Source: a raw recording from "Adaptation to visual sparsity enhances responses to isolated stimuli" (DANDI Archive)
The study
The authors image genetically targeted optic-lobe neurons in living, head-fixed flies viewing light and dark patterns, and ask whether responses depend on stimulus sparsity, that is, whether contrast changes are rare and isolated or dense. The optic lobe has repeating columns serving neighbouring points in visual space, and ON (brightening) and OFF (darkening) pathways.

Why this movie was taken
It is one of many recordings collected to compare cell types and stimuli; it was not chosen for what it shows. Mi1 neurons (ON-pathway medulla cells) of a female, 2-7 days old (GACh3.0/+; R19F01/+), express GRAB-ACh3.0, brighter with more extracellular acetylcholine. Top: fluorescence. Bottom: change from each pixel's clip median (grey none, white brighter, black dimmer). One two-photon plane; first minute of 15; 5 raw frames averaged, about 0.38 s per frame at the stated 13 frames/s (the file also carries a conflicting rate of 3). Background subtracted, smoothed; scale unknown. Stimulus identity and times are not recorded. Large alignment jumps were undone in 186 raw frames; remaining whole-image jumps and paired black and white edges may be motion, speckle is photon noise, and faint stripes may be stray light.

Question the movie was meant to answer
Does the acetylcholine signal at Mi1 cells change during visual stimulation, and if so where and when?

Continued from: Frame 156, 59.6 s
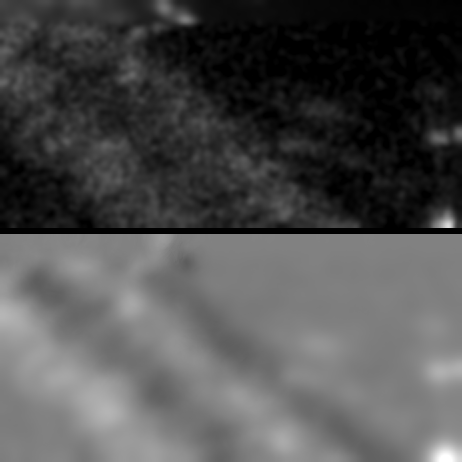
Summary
Mi1 neurons repeat across the medulla's columns. In other work, brightening excites them because the L1 signal is sign-inverted by glutamatergic and GABAergic inhibition [PMC6845231]. GRAB-ACh3.0 on Mi1 membrane reports nearby acetylcholine, from Mi1 or cholinergic neighbours, not Mi1 voltage.

The sensor outlines two bands of arbor, probably two medulla layers. They start bright and fade over about three seconds. Seven brief pulses then follow every two seconds, at 4.2, 6.2, 8.1, 10.0-10.4, 12.3, 14.2 and 16.2 s, in both bands. From about 18.5 s the landmark's end holds a sustained excess. A wave runs from that end to the far end at 26.5-27.7 s, and another runs back at 37.7-38.8 s. Both bands brighten together at 45.4 s, the far end at 54.2-54.6 s, and the landmark's end and middle at 56.5-56.9 s.

The brain also moves. It is displaced for much of 0.4-5.8 s, and again near 29.6, 42.3-43.8, 50.0-51.9 and 59.6 s, when different tissue probably enters the plane. Those lurches, and the brightening at 50.8 s, are best read as movement.

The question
Yes, very probably: the acetylcholine signal at Mi1 changes with visual stimulation, although the file names no stimulus. Four other flies recorded the same way pulse at the same times between 4 and 17 s, two of them almost motionless, and the pulses coincide with small rises in background noise, as stray light from flashes would cause. That light is far too weak to make the arbor signal. The landmark's two sites do not predict arbor brightness. Between pulses the arbors return to a steady level, and each pulse lifts them by roughly half and fades within about a second. Later waves also occur at similar times in other flies; their timing agrees less exactly, as expected if each fly's columns view different points. The flashes engage nearly all imaged columns in both bands, and the waves engage successive columns. Times assume 13 frames/s. Pulse sizes near lurches are unreliable, and the source of the acetylcholine is not shown.

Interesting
1. Brightening travels along both layers in about 1.2 s, first one way (26.5-27.7 s) and later the other (37.7-38.8 s). A bright edge or bar crossing the retinotopic map in opposite directions would do this. The order is clear, the stimulus inferred. Align the recording to the stimulus log and compare each column's delay with its receptive field.

2. The arbors brighten at light onset and fade within about a second, in this fly and in still ones. Adaptation of the releasing cells or clearance could set the fade. The outer band rises proportionally more than the inner band during flashes, about 90% against 35% at 12.3 s, but coarse comparisons in other flies do not repeat this. Repeat with longer steps, layer markers and a cholinesterase blocker, and silence Mi1 output to find the source.

3. The medulla returns to the same displaced positions. Far-outside spots at 29.6, 42.7 and 59.6 s resemble those at 5.8 s, and the close pair at 50.8 s matches that at 0.8 s in spacing. Muscle activity could move the brain. Film the fly's legs and proboscis while imaging an inert red marker, and trace the spots in a z-stack.

